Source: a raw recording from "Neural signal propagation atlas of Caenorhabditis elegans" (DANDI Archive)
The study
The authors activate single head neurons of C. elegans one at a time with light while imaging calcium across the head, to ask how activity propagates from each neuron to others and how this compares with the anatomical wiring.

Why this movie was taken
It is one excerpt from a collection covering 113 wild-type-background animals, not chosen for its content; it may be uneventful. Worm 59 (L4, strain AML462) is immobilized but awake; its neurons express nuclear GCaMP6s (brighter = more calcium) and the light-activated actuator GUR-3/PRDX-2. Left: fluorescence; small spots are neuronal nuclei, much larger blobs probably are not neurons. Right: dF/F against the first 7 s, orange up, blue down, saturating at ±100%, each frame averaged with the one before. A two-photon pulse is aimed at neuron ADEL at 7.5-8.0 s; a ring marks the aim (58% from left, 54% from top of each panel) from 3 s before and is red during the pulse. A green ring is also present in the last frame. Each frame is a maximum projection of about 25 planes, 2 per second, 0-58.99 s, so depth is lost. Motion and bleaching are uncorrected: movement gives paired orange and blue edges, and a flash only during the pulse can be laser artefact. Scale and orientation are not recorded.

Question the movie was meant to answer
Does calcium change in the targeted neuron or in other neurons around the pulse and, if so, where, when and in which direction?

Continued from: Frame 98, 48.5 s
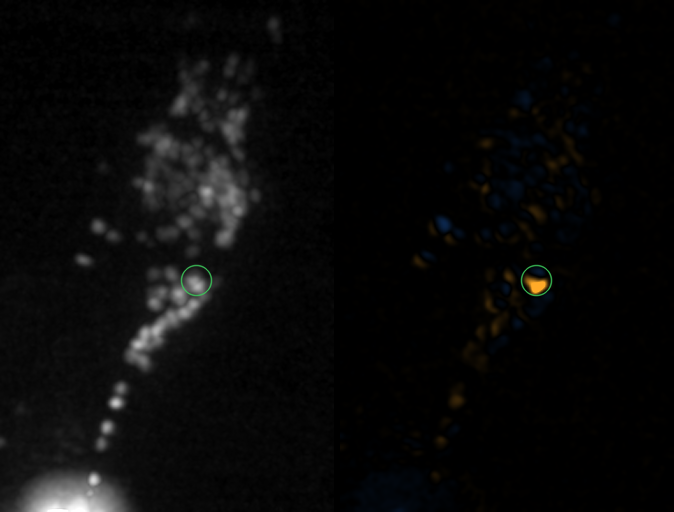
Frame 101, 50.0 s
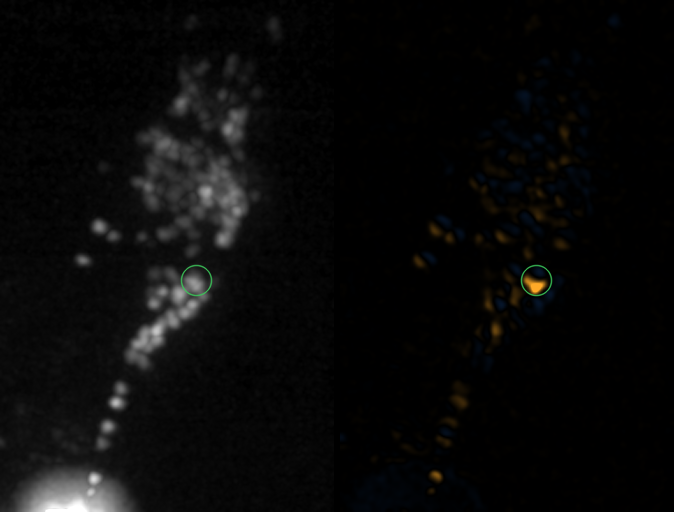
ADEL, or the nucleus overlapping it, stays far above rest 42 s after the light ended, and continues its slow decline. The part of the dF/F patch at the ceiling shrinks from 49.0 s onward on both sides, and raw fluorescence slips from about 2.1 to 1.8 times rest by 50.0 s. A drop of that size within a second is too fast for the trend of the past 25 s, and the two lobes blur at the same moment, so focus loss probably adds to a real fall in calcium. The slow trend fits removal overtaking entry as GUR-3/PRDX-2 drive fades.

The tissue is clearly shifting. The most anterior lateral nucleus goes from mostly dimmed to balanced paired edges, and similar pairs spread through the posterior group. A nucleus beside the large body brightens at 49.5-50.0 s, but so brief a rise during movement does not establish a partner response. Dimming in the main ganglia breaks up, further weakening the case for inhibition.

The dim nucleus just anterior to ADEL keeps most of its rise, about 40-50% above rest, through this movement, which makes it a better candidate for real calcium than its flickering neighbours.

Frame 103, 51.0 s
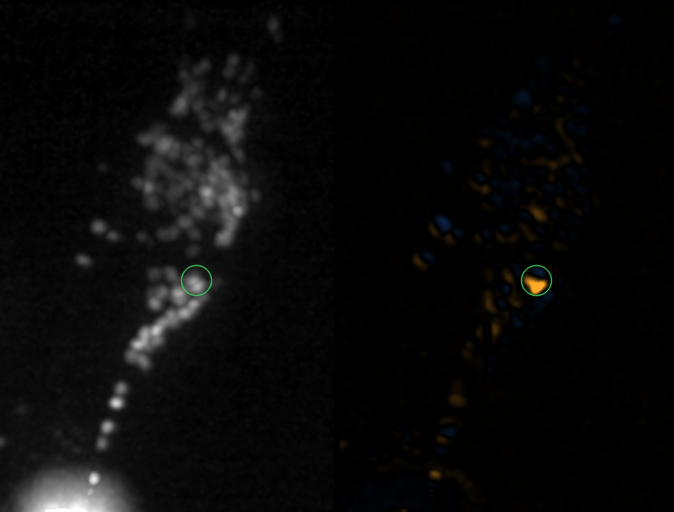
ADEL, or the nucleus overlapping it, is at about twice its resting fluorescence 43 s after the light ended. The part of the dF/F patch at the ceiling widens again, and the diffuse raw nucleus resolves into two bright lobes by 50.5 s, still visible at 51.0 s. Regained brightness this fast fits refocusing on packed nuclei better than a new burst of calcium entry. It undoes only the sudden dip of 50.0 s: the level stays well below the peak of 20-25 s, so the slow loss of calcium continues.

The dim nucleus just anterior to ADEL shows a faint but steady rise in both raw fluorescence and dF/F, while the nuclei beside it do not brighten. It may be gaining calcium, though focus change is still possible.

Elsewhere in the main ganglia, the bright nucleus dims while the small edge nucleus brightens, repeating the exchange seen around 41-42 s. This could be opposing activity, but its return with shifting tissue favours focus change. The most anterior lateral nucleus again looks mostly dimmed, and the rise beside the large body weakens as a faint bright rim appears there, both consistent with movement.

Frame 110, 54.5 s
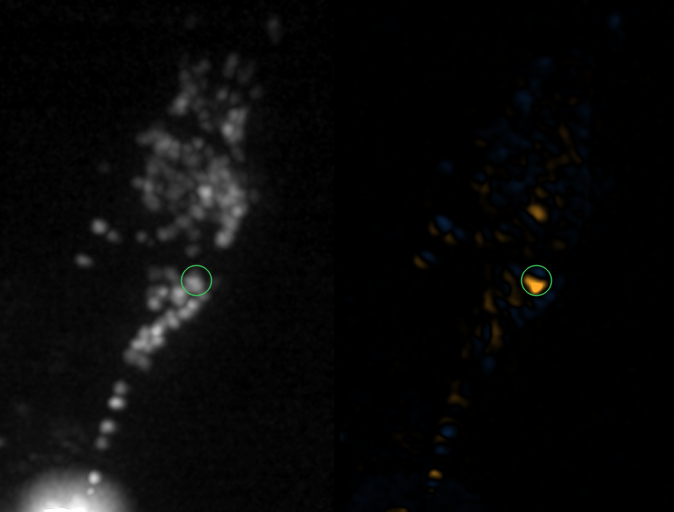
A small neuron in the main ganglia, just anterior to ADEL, is gaining calcium and is the best candidate so far for a change in another cell. Its dF/F rise becomes compact from about 53 s and is strongest at 54.0-54.5 s, without an equally strong dim partner. In raw fluorescence its nucleus, barely visible at rest, now stands out, about 70-80% brighter, while the nuclei on either side keep their brightness, so movement explains it poorly. The rise has been gradual, growing since about 45 s, and the cell lies near the ganglion's posterior edge.

Starting nearly 40 s after the pulse, it could be a slow peptide or dopamine effect, activity passed through several cells, or a spontaneous event unrelated to ADEL. A slow drift of this one nucleus into focus is less likely but not excluded, since the bright nucleus nearby again exchanges brightness with the small edge nucleus.

ADEL, or the nucleus overlapping it, is still at about 1.9-2.0 times its resting fluorescence 46.5 s after the light ended. The dF/F core remains clipped, but the raw level has lost over two fifths of its peak rise, so calcium is slowly recovering.

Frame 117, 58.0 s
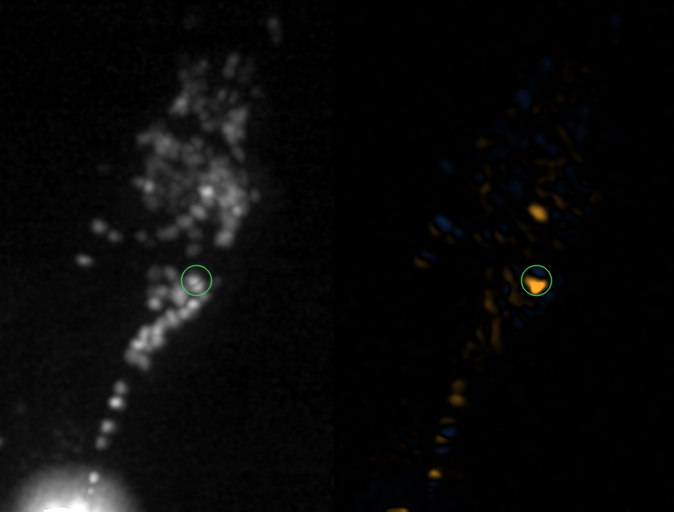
The small neuron in the main ganglia keeps gaining calcium, which strengthens the case for a real response or event in a cell near ADEL. Its dF/F spot stays compact and in place from 54.5 to 58.0 s and is strongest at 58.0 s. Its nucleus is now about twice its resting brightness in raw fluorescence, while its immediate neighbours do not change. No equally strong dim partner appears, unlike the paired edges on the isolated lateral nuclei. A slow climb in one nucleus among steady ones fits calcium better than movement. Its onset, nearly 40 s after the pulse, is late for direct synaptic drive. A slow peptide or dopamine effect, a multi-step relay or spontaneous activity are all possible, and one trial cannot separate them.

ADEL, or the nucleus overlapping it, continues its slow recovery, at about 1.9 times its resting fluorescence 50 s after the light ended. The size of the saturated dF/F core varies with focus and does not track this decline. Two anterior cord nuclei are weakly brighter, but opposing edges farther along the cord favour movement.

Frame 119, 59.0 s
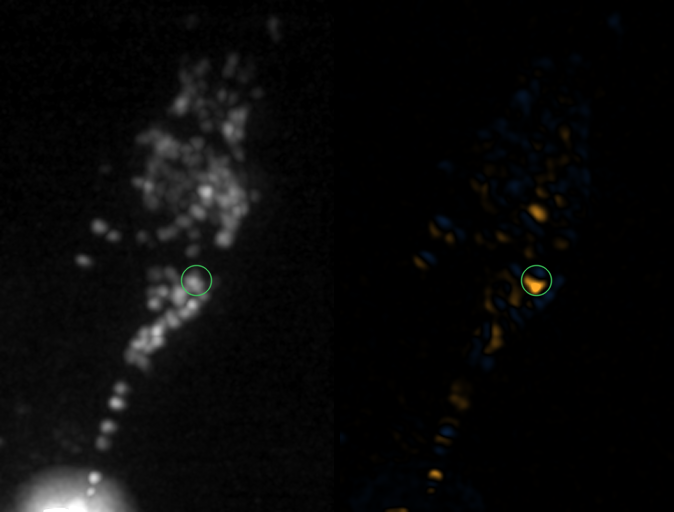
ADEL, or the nucleus overlapping it, ends the recording only partly recovered, 51 s after the light ended. Its raw fluorescence is about 1.8 times rest, so roughly half of the peak rise has gone. The two raw lobes also blur into one dimmer spot by 58.5 s, and stronger paired edges on the isolated lateral nuclei and along the posterior group again point to a shift. Movement therefore adds to the last small drop, but not to the steady decline behind it, during which the other head nuclei kept their overall brightness.

The small neuron in the main ganglia remains about twice as bright as at rest. Its dF/F spot weakens slightly by 59.0 s, with faint dim edges, but its raw level varies as much between neighbouring frames, so this is not yet a decline. It is probably a late calcium rise in another neuron.

The movie therefore supports a slow calcium rise at the target, climbing from about 12-14 s, highest at about 20-25 s and then slowly recovering, probably as GUR-3/PRDX-2 drive fades. It shows no convincing prompt excitation or inhibition of a partner. One trial cannot tell whether the later rises elsewhere depend on ADEL.

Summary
The head ganglia of this awake worm signal through graded voltage changes, synapses, gap junctions and diffusing transmitters, and nuclear GCaMP6s reports the resulting calcium with a delay. The network was quiet for the first 7 s. During the pulse (7.5-8.0 s), ADEL's position flashed along with a haze over tissue lacking distinct nuclei. Most of this vanished at 8.5 s, so it was probably laser-excited light. A rise of about 15% remained until 12.5 s, then climbed steeply, reaching the +100% dF/F ceiling by about 17 s.

ADEL, or a nucleus overlapping it, peaked at about 2.7 times its resting fluorescence at 20-25 s. It then declined slowly, to about 2.2 times at 40 s and 1.8-1.9 times at the end, losing about half of the rise. The dF/F ceiling hides this decline, and the other nuclei kept their overall brightness, so bleaching of the field does not explain it. GUR-3/PRDX-2 signalling that outlasts the light probably kept the cell depolarized and then faded. Elsewhere, most changes followed movement or focus, but a few nuclei changed more smoothly.

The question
The movie answers this partly. Calcium rises at the target: small at 11.0 s, growing from 12.5 to about 19 s, highest at 20-25 s, and half recovered by 59.0 s. Growth after the light ended, with brighter raw fluorescence, argues against laser artefact or simple displacement. In movies of two other animals, pulses at IL1VR and AVHL were also followed by a brief flash, then a rise over several seconds and a slow decline. This supports the pulse as the cause, although a third, aimed at CEPV, showed little. Whether ADEL alone is the source is less certain, because nuclei are packed in projection.

No other neuron shows a convincing prompt rise or fall. Later candidates are two anterior nuclei that rise with the target (from about 13-16 s, by about 65% and 30%) and return by about 32-40 s; a neighbouring pair in the main ganglia that brightens from 41.5 s, by up to 75%, and partly decays; and a nucleus just anterior to ADEL that climbs from about 45 s and doubles by 58 s. Their link to the pulse is unproven. The middle of the main ganglia dims gradually by 10-20%, which could be bleaching or focus rather than inhibition.

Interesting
1. The target's calcium climbs steeply only seconds after the pulse and recovers over tens of seconds. I am confident of this time course, not its cause: lasting actuator signalling, slow calcium removal or mild light-induced injury would all fit, but slow recovery speaks against a locked-on state. Repeating the pulse at several powers, with and without GUR-3/PRDX-2, and following recovery for minutes would separate them.

2. The target has two lobes at fixed positions. The one at the aim stays raised straight after the pulse and peaks near 2.7 times rest. The posterior one starts from about 12 s and reaches nearly five times its low resting level, while tissue at the anterior side of the aim dims. Two neurons may be active, one perhaps following the other, or one nucleus may be uneven. The original depth planes, with a calcium-insensitive nuclear marker and cell identification, could resolve this.

3. A nucleus just anterior to ADEL doubles its raw fluorescence late in the movie while its neighbours stay flat. I am fairly confident that it is a calcium rise, but not that ADEL caused it. It could be a slow dopamine or peptide effect, a relay, or spontaneous activity. Motion-corrected repeats, sham pulses, and *cat-2* (dopamine synthesis) or *unc-31* (dense-core vesicle release) mutants would test it.

